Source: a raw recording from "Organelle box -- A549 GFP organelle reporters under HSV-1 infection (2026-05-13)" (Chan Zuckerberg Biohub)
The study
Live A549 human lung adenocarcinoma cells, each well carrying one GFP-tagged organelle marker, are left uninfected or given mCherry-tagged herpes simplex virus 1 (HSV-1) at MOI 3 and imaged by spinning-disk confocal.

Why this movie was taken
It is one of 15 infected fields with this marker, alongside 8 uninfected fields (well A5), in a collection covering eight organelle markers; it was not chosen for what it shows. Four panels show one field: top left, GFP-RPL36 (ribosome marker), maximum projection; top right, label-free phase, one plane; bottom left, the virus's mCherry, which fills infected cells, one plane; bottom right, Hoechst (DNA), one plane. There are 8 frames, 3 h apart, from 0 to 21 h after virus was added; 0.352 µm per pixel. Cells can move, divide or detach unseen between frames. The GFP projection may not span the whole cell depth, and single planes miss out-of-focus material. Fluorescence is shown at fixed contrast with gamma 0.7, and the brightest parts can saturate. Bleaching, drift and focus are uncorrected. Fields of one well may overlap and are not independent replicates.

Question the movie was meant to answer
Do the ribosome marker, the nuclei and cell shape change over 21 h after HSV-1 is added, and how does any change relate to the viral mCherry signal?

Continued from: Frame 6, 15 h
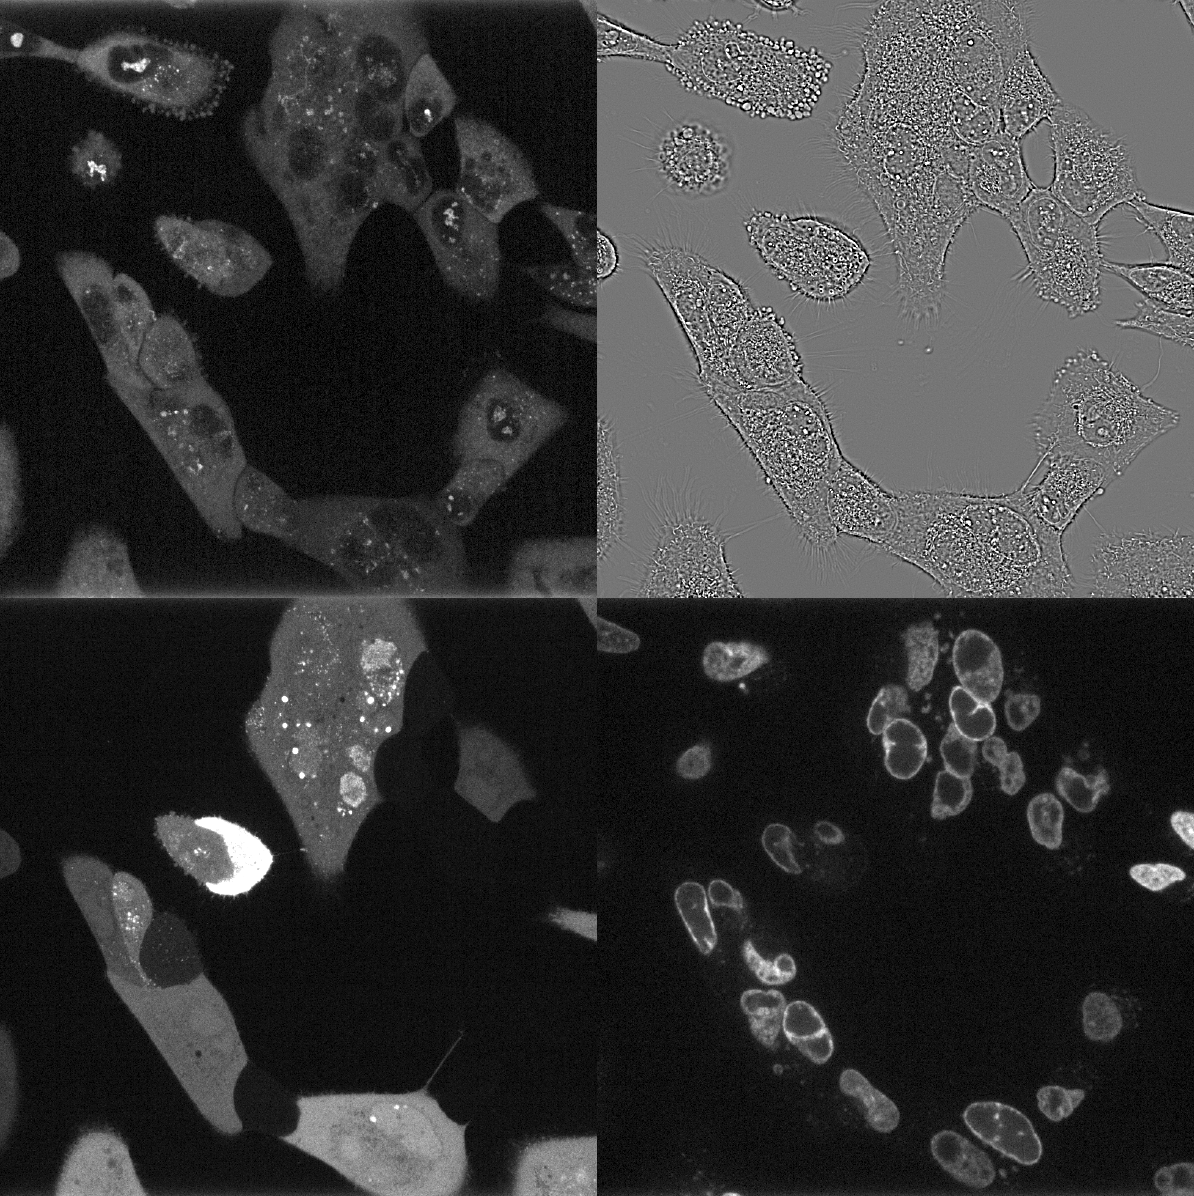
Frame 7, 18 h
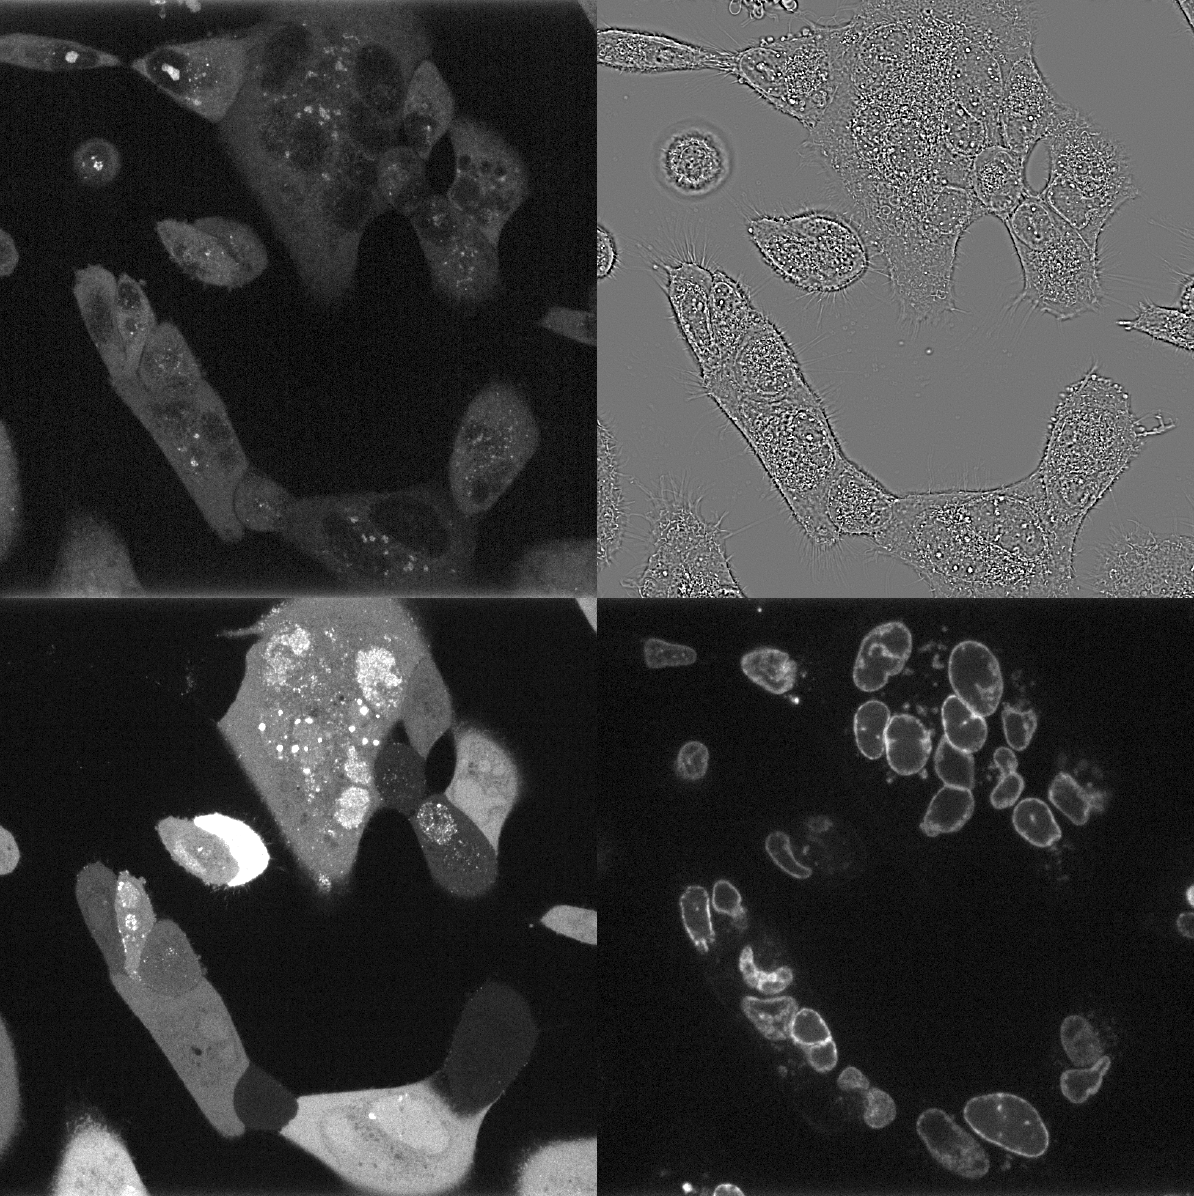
Infection is now overtaking cells that had held out, and their nucleoli fail while mCherry is still low. The spread right-hand cell loses its bright RPL36 nucleoli and becomes faintly mCherry-positive. It and its small neighbour now form one outline around two nuclei, so they have probably fused. The cell below and right of the syncytium also swaps bright nucleoli for a hollow, rim-stained nucleus. Granular mCherry fills that nucleus while its cytoplasm stays dim, suggesting that some reporter associates with viral material or nuclear compartments.

Granular nuclear mCherry also strengthens in the syncytium, whose nuclei are now mostly rim-stained. Cytoplasmic RPL36 persists in these cells, with bright puncta whose nature is unknown.

The upper-left cell has lost most of its blebs and flattened against the syncytium, so its blebbing was reversible. It keeps a bright nucleolus and its cytoplasm does not fill with mCherry: contact alone has not produced detectable fusion. A new cluster of mCherry puncta beside its nucleus, however, suggests that virus or virus-derived material is inside or on it. The brightest cell likewise still has a sharp border.

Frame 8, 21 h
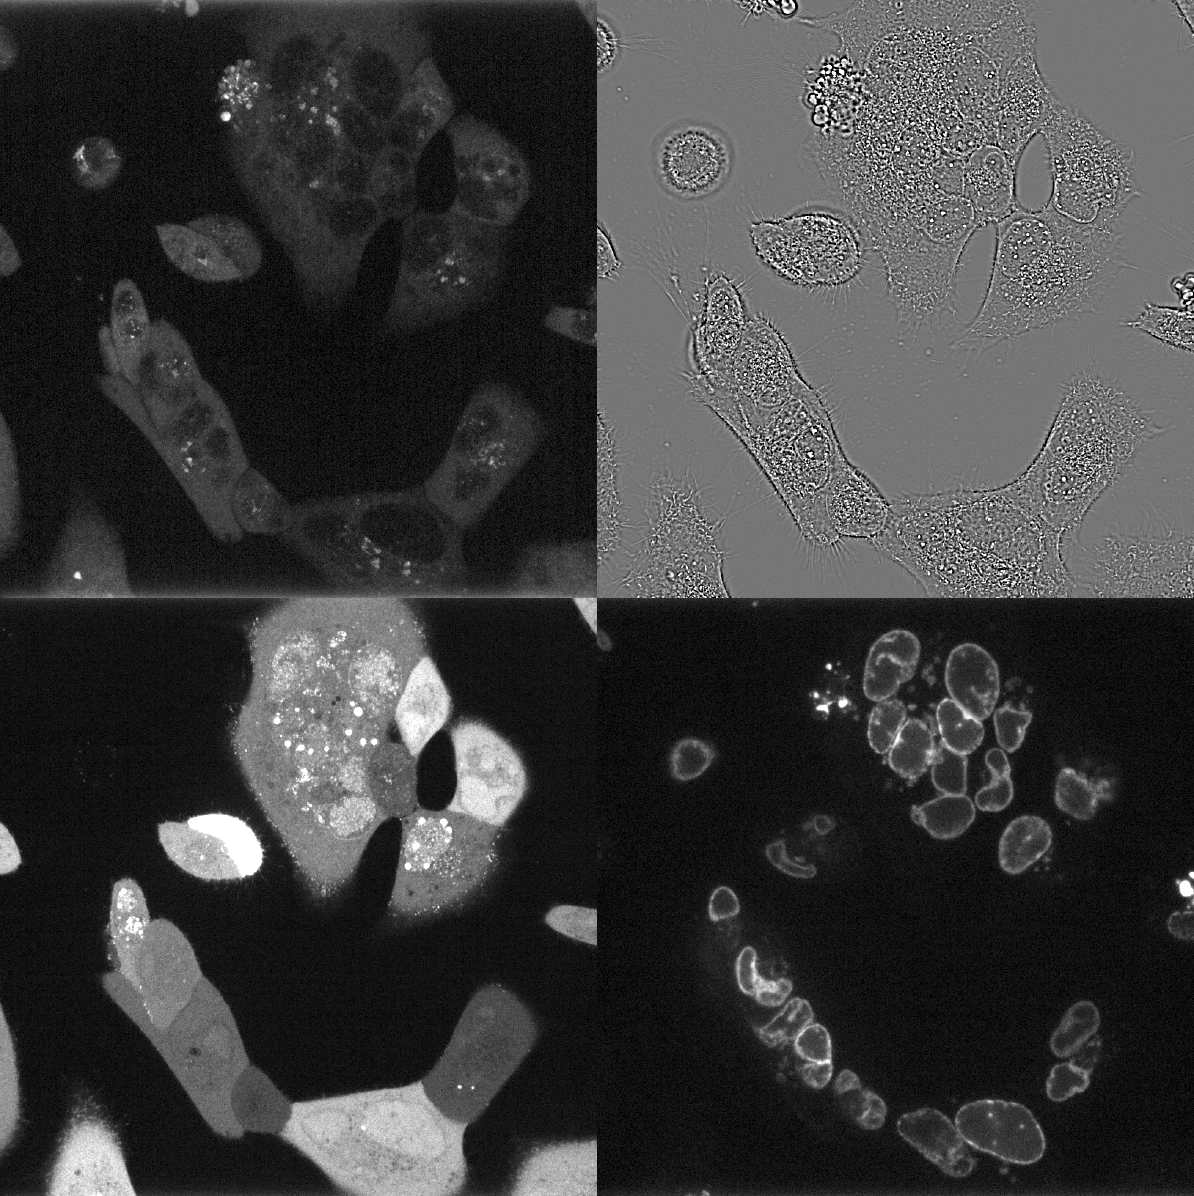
Infection is now nearly field-wide, while one holdout appears to have died. At the site of the upper-left cell, which never filled with mCherry, a cluster of blebs holds bright RPL36 and dense Hoechst fragments, strongly suggesting apoptosis. Its flattening at 18 h was therefore only a temporary recovery; abortive infection or stress could explain its death. In the lower-left cluster an infected cell is probably lost too: its large rim-stained nucleus is no longer visible and only a thin mCherry-positive margin remains.

Late expression continues from very different starting levels. The small cell right of the syncytium reaches strong mCherry and the right-hand fused cell only a moderate level, yet both rise about 3.5-fold above background. The cell below the syncytium re-spreads and gains large mCherry bodies around its granular nucleus, perhaps viral protein assemblies. In the syncytium, nuclear mCherry becomes more diffuse and small puncta line its margin, possibly virus-related material, though a focal shift could contribute.

In infected cells, rim-stained nuclei and cytoplasmic RPL36 persist without restored compact nucleoli. The isolated round cell still lacks diffuse mCherry, but its nucleus has become hollow, its RPL36 is pushed to the nuclear margin and a few mCherry puncta ring it. It is probably infected, so low reporter does not mean an unaffected nucleus.

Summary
Ribosome assembly runs through the nucleus: RPL36 made in the cytoplasm enters nucleoli, joins rRNA and leaves within large subunits. At 0-3 h the A549 cells showed this, with bright nucleoli, filled cytoplasm and mostly flat shapes. By 6 h cells were retracting, and one two-nucleus cell had rounded with barely detectable mCherry. Reporter was clear in about five cells at 9 h, strongest in that one. HSV-1 replicates its DNA in the nucleus, so the hollow, rim-stained nuclei that spread from 9 to 21 h probably reflect replication compartments displacing chromatin outward, as measured in other cells [PMC6832731]. Bright nucleoli broke up or vanished, while RPL36 remained in the cytoplasm. From 12 h some infected cells appeared to share cytoplasm, and the top syncytium had absorbed neighbours by 15 h. Holdouts became mCherry-positive by 18-21 h, one cell without diffuse mCherry fragmented as in apoptosis, and an isolated round cell remodelled its nucleus with only mCherry puncta.

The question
All three features change, and uninfected fields do not show the same changes. Rim-stained nuclei rise from none at 0 h to about three quarters at 21 h, against 6% or fewer in two uninfected fields. The nucleolar-to-cytoplasmic RPL36 ratio falls from about 2.3-2.8 (0-6 h) to 1.2, while uninfected cells keep about 1.8-2.7. Across nuclei from 9 to 21 h, nucleolar loss goes with mCherry at least as well as with rim staining, and neither predicts it tightly: nucleoli can fail while mCherry is low, and at 12 h some nuclei in mCherry-positive territory kept them. Shape changes early: cell area shrinks from 6 h, before most cells show mCherry, in all three infected fields examined, while three uninfected fields kept spreading, so imaging stress alone is an unlikely cause; yet some infected cells re-spread. Cytoplasmic RPL36 dims by about 70%, against about 30% in uninfected cells, so bleaching does not explain it all; altered cell thickness or reduced supply could. In other work HSV-1 lowers ribosomal-subunit supply [PMC12204162]. Translation was not measured.

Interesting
First, fusion looks selective. The syncytium absorbed some neighbours by 15 h, yet adjacent cells kept sharp mCherry borders to 21 h; broad multinucleate mCherry-positive territories occur in two other infected fields. Differences in viral glycoproteins or receptors could decide this. I am fairly confident of fusion, not of its cause; mixing differently labelled cells, with glycoprotein B blocked, would test it.

Second, mCherry has two patterns: smooth in some cells, granular in nuclei with cytoplasmic puncta in others, notably the syncytium and the cell below it. It could mark viral assemblies, stage differences or virus variants. The patterns are clear, their meaning uncertain; checking the reporter construct and staining for capsids and ICP8 (replication compartments) would help.

Third, reporter and nuclear state can separate. A neighbour of the brightest cell had a hollow nucleus at 12 h while its mCherry was low, and by 21 h the isolated round cell had a hollow nucleus and displaced RPL36 with mCherry only in puncta. Slow or restricted viral expression, or early cell death, could explain it. The observation is clear but rests on two cells; staining for ICP4, ICP8 and cleaved caspase-3 would separate these.

